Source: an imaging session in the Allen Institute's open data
# A resting visual cortex rings briefly at five hertz

When this mouse stood still and a long run of identical striped patterns was broken by a rotated one, its visual cortex did not become more active. It rang. Neurons in two areas, at every depth imaged, fell and rose together three times at about five cycles per second. The same picture did this even when it was no surprise. When the mouse ran, it produced only a trace of the rhythm.

Running changed much else. During flashed stripes it quietened the uppermost neurons, roused the deepest, and removed most of a shared rise and fall, leaving a pattern that followed the eyes. Yet the cells reported which stripes were on the screen equally well in both states. The classic signature of surprise, an enlarged response to a rare stimulus, was large only in a thin sheet of cells at the top of primary visual cortex, and only during running.

## The circuit and the experiment

Primary visual cortex (V1) receives signals from the eye through the thalamus, mainly in its middle layer, layer 4. Layers 2 and 3 above it pass them to other areas, including the neighbouring lateromedial area (LM). Layer 5 below sends output out of the cortex. Feedback from higher areas arrives largely at the surface. One theory holds that this circuit predicts its input and signals the errors. A simpler one holds that cells tire of whatever is repeated, which is called adaptation.

This session from the Allen Institute's OpenScope project followed 2,205 neurons for 73 minutes in one male mouse, 101 days old. Of these, 1,347 were in V1 and 858 in LM. Each area was imaged at four depths, near 65, 190, 300 and 400 µm. These correspond roughly to the border of layers 1 and 2, layer 2/3, layer 4 and upper layer 5. Excitatory and inhibitory neurons alike carried a fast calcium indicator, jGCaMP8s, concentrated in the cell body. "Activity" below means firing inferred from its fluorescence.

The mouse had no task. Drifting stripes, or gratings, appeared for 0.37 s every 0.7 s. In the main block one grating, the standard, appeared 2,134 times. Four rare events interrupted it 35 times each: a grating rotated by 45° or by 90° (the deviants), a motionless grating (a halt), and a blank (an omission). In mixed blocks before and after, 14 directions, halts and omissions were all equally likely. The mouse also saw rapid sequences, irregularly timed gratings, a continuous grating of varying speed, small patches, and a movie played twice.

It ran for 68% of the session, typically at 25 cm/s, and rested for 30%, sometimes for minutes on end. Its pupil was about 45% wider during running. Running and arousal went together, so "running" here stands for both.

## 1. At rest, a rotated grating sets both areas ringing

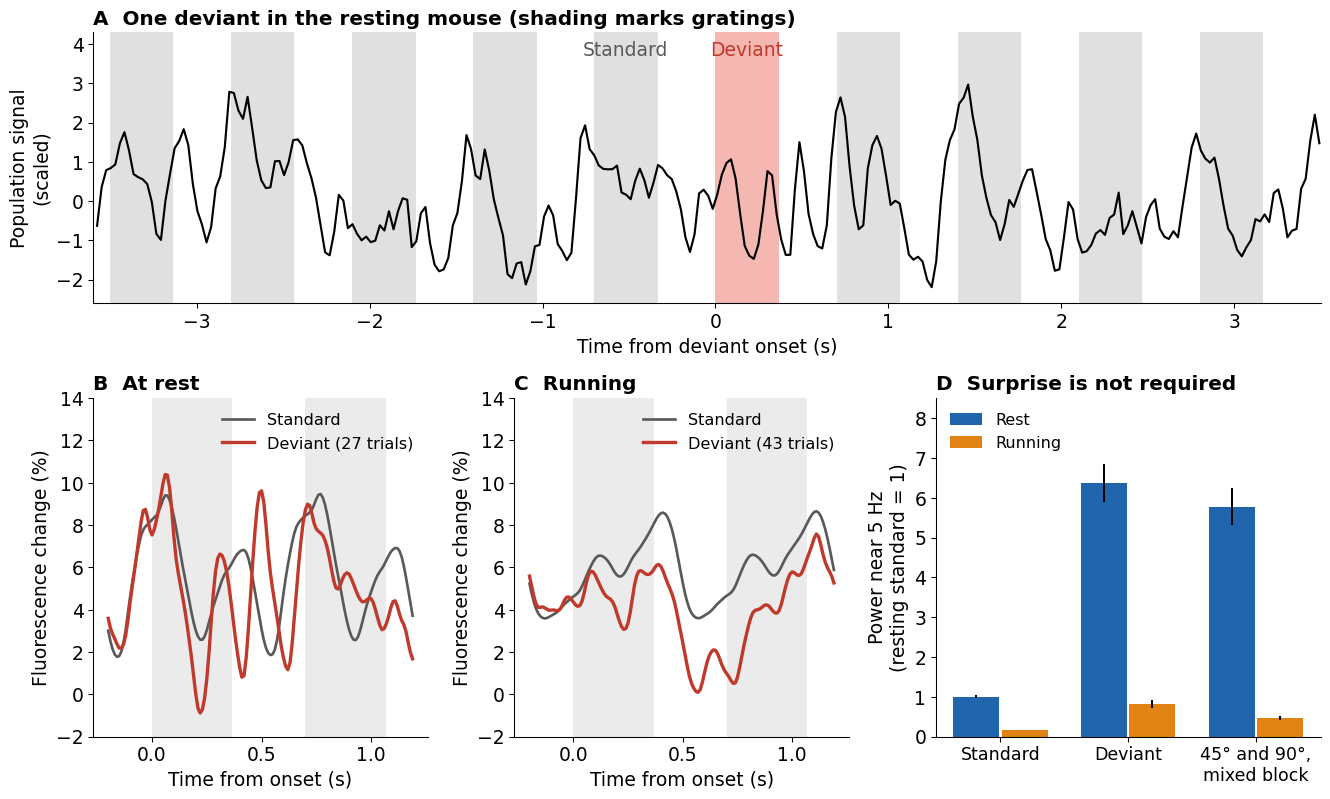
The resting population dipped twice with each standard, once after it appeared and once after it vanished. A deviant produced a faster sequence, with troughs at 0.22, 0.42 and 0.63 s (panels A and B), although the last may partly be a response to the grating vanishing. The typical frequency was 4.8 Hz, and power near that frequency was 6.4 times that after a standard. Of 27 deviants seen at rest, 24 rang more strongly than 95% of standards. Average activity, meanwhile, was 1.03 times that for a standard. The deviant changed the timing of the population's firing and hardly its amount.

Each plane was imaged only 9.5 times a second, but gratings fell at varying moments between frames, which revealed the rhythm. All eight planes rang near 5 Hz, with peaks within about 30 ms of one another. Between 84% and 96% of the cells in a plane swung in step. Running cut the power after deviants to about one eighth (panels C and D), although deviants still exceeded standards.

The rhythm appears to be neural. The wheel stayed still, and the swing was 1.5 to 3 times larger in cell bodies than in the surrounding mesh of fibres, the neuropil. Cells that most favoured the grating on the screen swung twice as far as the others, which a shaking brain would not explain. During the continuous grating the resting cortex showed a weaker rhythm near 4 Hz, whether the stripes drifted slowly or quickly.

The ringing does not need surprise. The same two gratings rang almost as strongly in the mixed block, at 5.8 times the standard's power. What mattered was orientation. The standard rang least of all 14 directions, at 2.0 times its earlier power, and the next four weakest all had stripes within 22.5° of its own, including its reverse at 3.4. This could be lasting adaptation or a built-in bias, since the standard showed no recovery over the mixed block. The mouse never rested in the first mixed block, so the standard was never seen fresh in this state.

Other work has described 3–5 Hz oscillations in the membrane voltage of mouse V1 neurons (Einstein and colleagues, 2017) and tied such rhythms to the loop between thalamus and cortex (Nestvogel and McCormick, 2022). A plausible mechanism is that a strong volley of input recruits inhibition, the thalamus rebounds, and the cycle repeats. An adapted input might strike that loop too softly. Days of exposure, by contrast, have been found to make a familiar grating ring more (Gao, Lim and Chubykin, 2021).

## 2. A common tide dominates at rest, and gaze during running

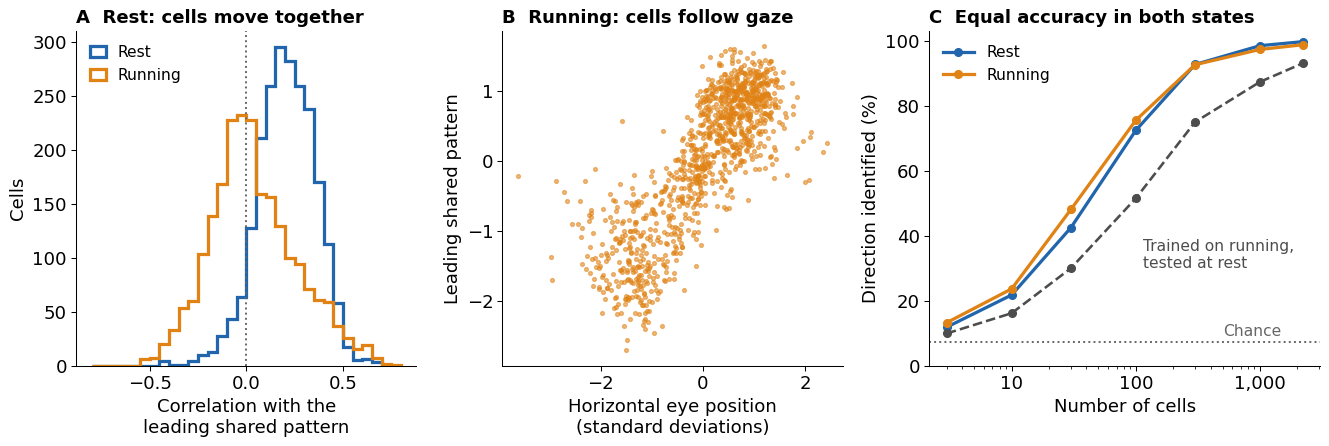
Responses to the standard varied from flash to flash, and some of that variation was shared. At rest the strongest shared pattern was a common tide that carried 88% of cells in the same direction (panel A). The fluorescence of a V1 cell and an LM cell was correlated at 0.033 on average, four times the 0.008 seen during running; for inferred firing the difference was about twofold. Like-tuned pairs across the two areas correlated at 0.038 at rest and unlike pairs at 0.030. During running, the values were 0.018 and 0.004, so what was lost was the part that ignored tuning.

The strongest pattern during running was nearly as large as the resting one, holding 5.4% of the variance against 6.6%. But it pushed about half the cells up and the rest down, and it tracked horizontal eye position with a correlation of 0.85 (panel B). The mouse shifted its gaze as it sped up and slowed down, and the pattern also tracked speed, at 0.71. With speed accounted for, the link to gaze remained 0.82. Gaze left its mark at rest too, beneath the tide: the cells predicted the eye's slow drift with a correlation above 0.8.

The probable cause is in the eye. Every grating began with its stripes in the same place on the screen, so a shift of gaze would move a bright stripe onto some cells' receptive fields and off others. Consistent with this, the influence of gaze nearly vanished during blanks and for stripes at right angles to the standard. What looks like an assembly of cells switching on spontaneously may be cells faithfully reporting a changed retinal image.

## 3. Direction is equally readable in both states

Ringing and stronger correlations might be expected to blur the message. They hardly did (panel C above). On trials held out from training, 100 randomly chosen cells identified which of 14 directions had been shown 74% of the time during running and 72% at rest. Chance is 7%. Three hundred cells reached 90% in both states, and the whole population reached 98% and 99%.

The code was similar in the two states, but not identical. A readout of all cells trained on the running mouse was 94% correct on the resting mouse half an hour later. With 100 cells it managed only 52%, against 71% on running trials from that same later block. The rhythm's visible cost was brief: at the first trough, instantaneous accuracy was 79% at rest against 93% during running, and a tenth of a second later both were at least 98%.

The same neurons also reported behaviour. Within the main block, two seconds of activity from 30 cells distinguished running from rest with 87% accuracy, and 100 cells gave 95%. The two messages probably coexist because direction lies in the differences between cells, which a common rise and fall leaves mostly intact.

## 4. During flashed gratings, running shifts activity from the surface to the depths

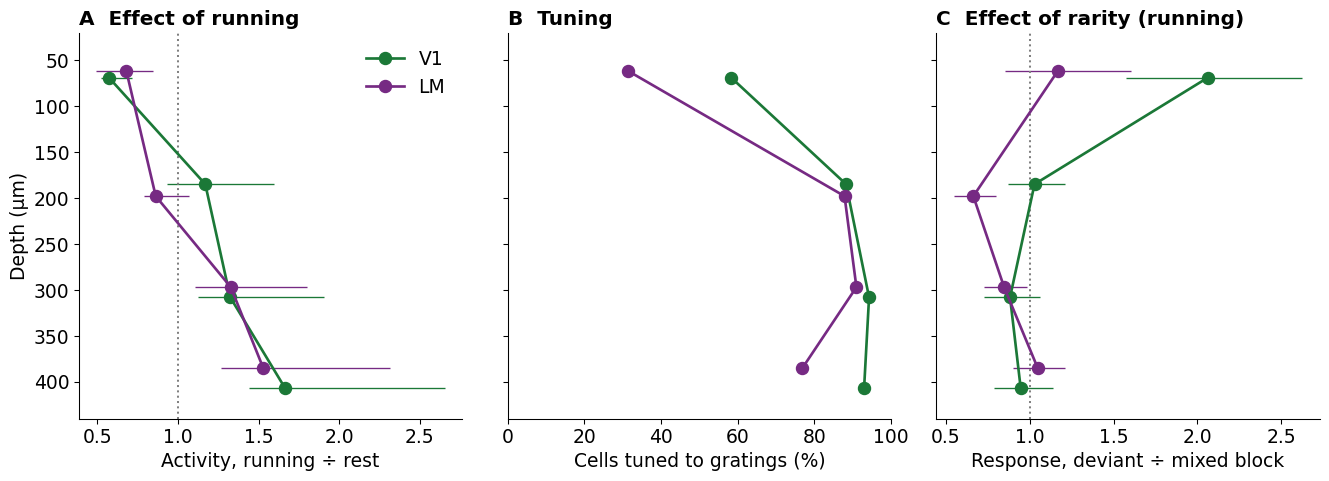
Running is known to strengthen visual responses in mouse cortex. Here its effect changed sign with depth (panel A, where bars span six long rests). Compared with those rests, adjacent running reduced activity in the top plane to 0.57 of its resting level in V1 and 0.68 in LM. In the deepest plane it raised activity 1.7-fold and 1.5-fold. Both effects appeared in both areas around all six rests. Across the main block, running significantly suppressed 60% of the top V1 cells and 75% of the top LM cells. It excited only 9% and 4%.

On eight occasions when the mouse stirred after resting, the deep cells' activity over the next ten seconds rose by a median of 2.6-fold in V1 and 2.1-fold in LM, even when the wheel barely turned. Averaged over the main block the gain was only about 15%, but inferred firing discounts slow changes. In four long runs, deep V1 fluorescence still held between half and all of its initial rise after a minute or more.

The surface suppression was visible in raw fluorescence too, but it depended on the stimulus. It was strongest in the grey gaps between gratings, faded during the continuous grating, and was absent during the movie. Part of it may therefore be the loss of the synchronous rebounds that flashes evoke at rest. Indeed, large abrupt calcium signals were more frequent at rest at every depth.

Acetylcholine is a candidate for the deep effect. In other mice, cholinergic fibres in visual cortex signal movement, enhance layer 5 responses without enhancing those of layer 2/3, and reduce correlations between cells (Yogesh and Keller, 2024). That the surface cells receive extra inhibition during arousal is a guess.

## 5. The few unselective cells lie mostly at the top

Below the top planes, 90% of cells distinguished among the 14 gratings. In the top planes only 58% did in V1 and 31% in LM (panel B). A hundred top LM cells identified direction on just 17% of running trials and 31% of resting ones, while a hundred from the next plane down scored about 85% in both.

Only about 55 cells, 2.5% of the total, showed no selectivity for gratings, patch position or moments in the movie; the count ranged from roughly 40 to 70 with the test used. Of the 55, 45 lay in the top planes, including 31 of the 108 top LM cells. Most still waxed and waned with the flashes, leaving 15 with no detectable link to the screen.

Responsiveness is known to rise from layer 2 towards layer 4 (O'Herron and colleagues, 2020), plausibly because the uppermost cells lie furthest from the main thalamic input. Some of these cells may also be layer 1 interneurons. However, the unselective cells were dim, so weak signals may have been missed, and wholly silent neurons may never have been detected.

## 6. Rarity enlarges responses at the top of V1

Adaptation was strong. Cells that preferred the standard responded to it half as much in the main block as in the mixed blocks, whether the mouse ran or rested. A true deviance signal requires more: a deviant must outdo the same grating in a mixed block.

During running, seven of the eight planes showed no such excess (panel C). The top V1 plane responded 2.1 times as strongly, with a 95% interval of 1.6 to 2.6. The excess held for both deviants and against both the earlier and the later mixed block. It was still 1.8-fold after allowing for time, speed, pupil and gaze. Ten of the plane's 204 cells supplied half of it, and largely different cells supplied it for 45° and for 90°. These cells therefore signalled a particular rare grating, with little sign of a general alarm.

The result has limits. At rest the ratio was only 1.1. Layer 2/3 of LM behaved inconsistently, with ratios of 0.66 during running and 1.3 at rest. The comparison also leaves out the session's first minute, which opened with a burst in every plane, 3.7 times the later response at the top of V1. Including that minute shrinks the deviant's mean advantage to an uncertain 1.3, although the median remains 1.9.

Deviance signals have been reported in the upper layers of V1 and interpreted as prediction errors (Gallimore, Ricci and Hamm, 2023, preprint). Recovery since the grating's last appearance does not explain this one: deviants that returned within 15 s drew 2.2 times the mixed-block response, and those that took longer 1.9 times. Slower adaptation, built up over minutes by the many similar gratings of a mixed block, remains a simpler possibility than prediction.

## 7. Blanks and halts drive more activity than rotated gratings

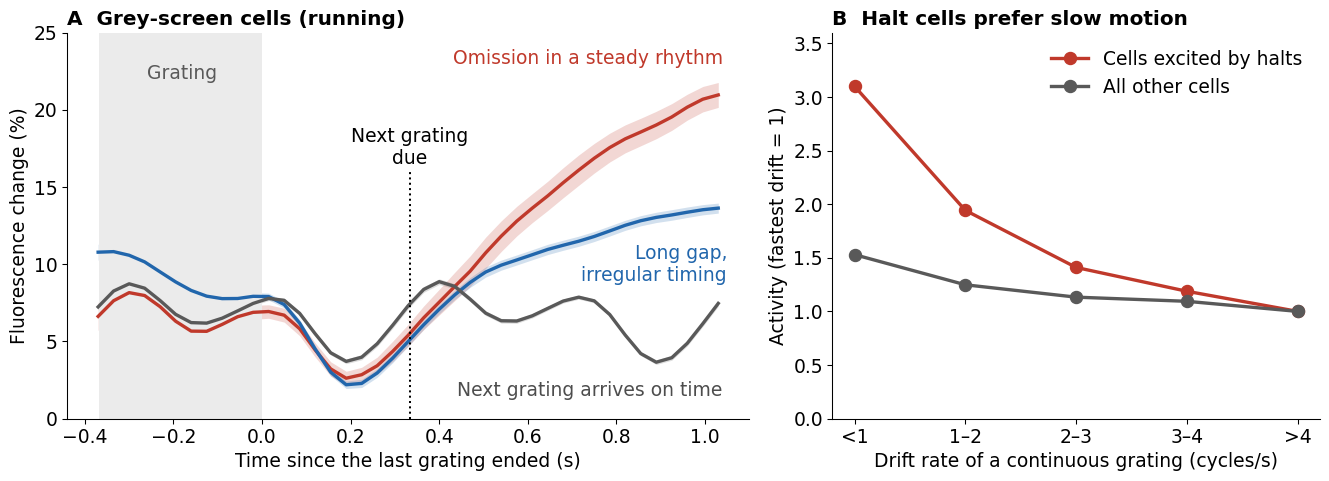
Showing nothing was among the most effective events in the main block. Over half a second, an omission raised total activity to 1.8 times the standard's level during running, and to 3.6 times on the seven occasions at rest. A group of 585 cells, 27% of the population, was more active during blanks than during gratings in the mixed blocks. In V1 their share grew from 14% at the top to 41% in the deepest plane. They were ordinary visual neurons in other respects, and 96% followed the movie reliably.

These grey-screen cells began to climb about 0.2 s after each grating ended, before the next was due (panel A). A punctual grating cut the climb short. An omission let it continue, and during running their activity reached four times its usual level. The climb began at the same moment when gratings came at irregular times and there was no beat to miss. The likeliest mechanism is release from inhibition driven by the gratings. Similar ramps in other mice have been found to run straight through the expected moment (Nitzan and Buzsáki, 2025) and have been attributed to relaxation after a stimulus (Huang and colleagues, 2026).

One detail does not fit neatly. During running, the climb in irregular gaps reached only 65% of its size during omissions, and it did not grow with the number of gratings just seen, as a simple rebound might. The remaining third could reflect an expectation of timing. It could also reflect slow adjustment to a greyer screen, since gratings filled 31% of the irregular block and 52% of the main one.

Halts nearly doubled total activity and excited 24% of cells. Those cells preferred slow motion. When the continuous grating slowed from over four cycles per second to under one, their activity rose 3.1-fold, against 1.5-fold in other cells (panel B). Cells that favoured halts responded about equally to them in the main and mixed blocks. Speed tuning probably explains their response.

## What this session suggests

In this one mouse, each kind of rare event seems to have stood out for a different reason. Rotated gratings set a resting circuit ringing, halts suited cells that like slow motion, and omissions gave suppressed cells time to recover. Little of this requires a prediction. The best remaining candidates are the extra third of the omission response and a small set of cells at the top of V1. The mechanisms are inferences, because neither the thalamus nor identified inhibitory cells were recorded. The firmest result is the contrast between states: rest and running reorganised when cells fired, which depths were active and which cells varied together, while direction stayed equally readable.

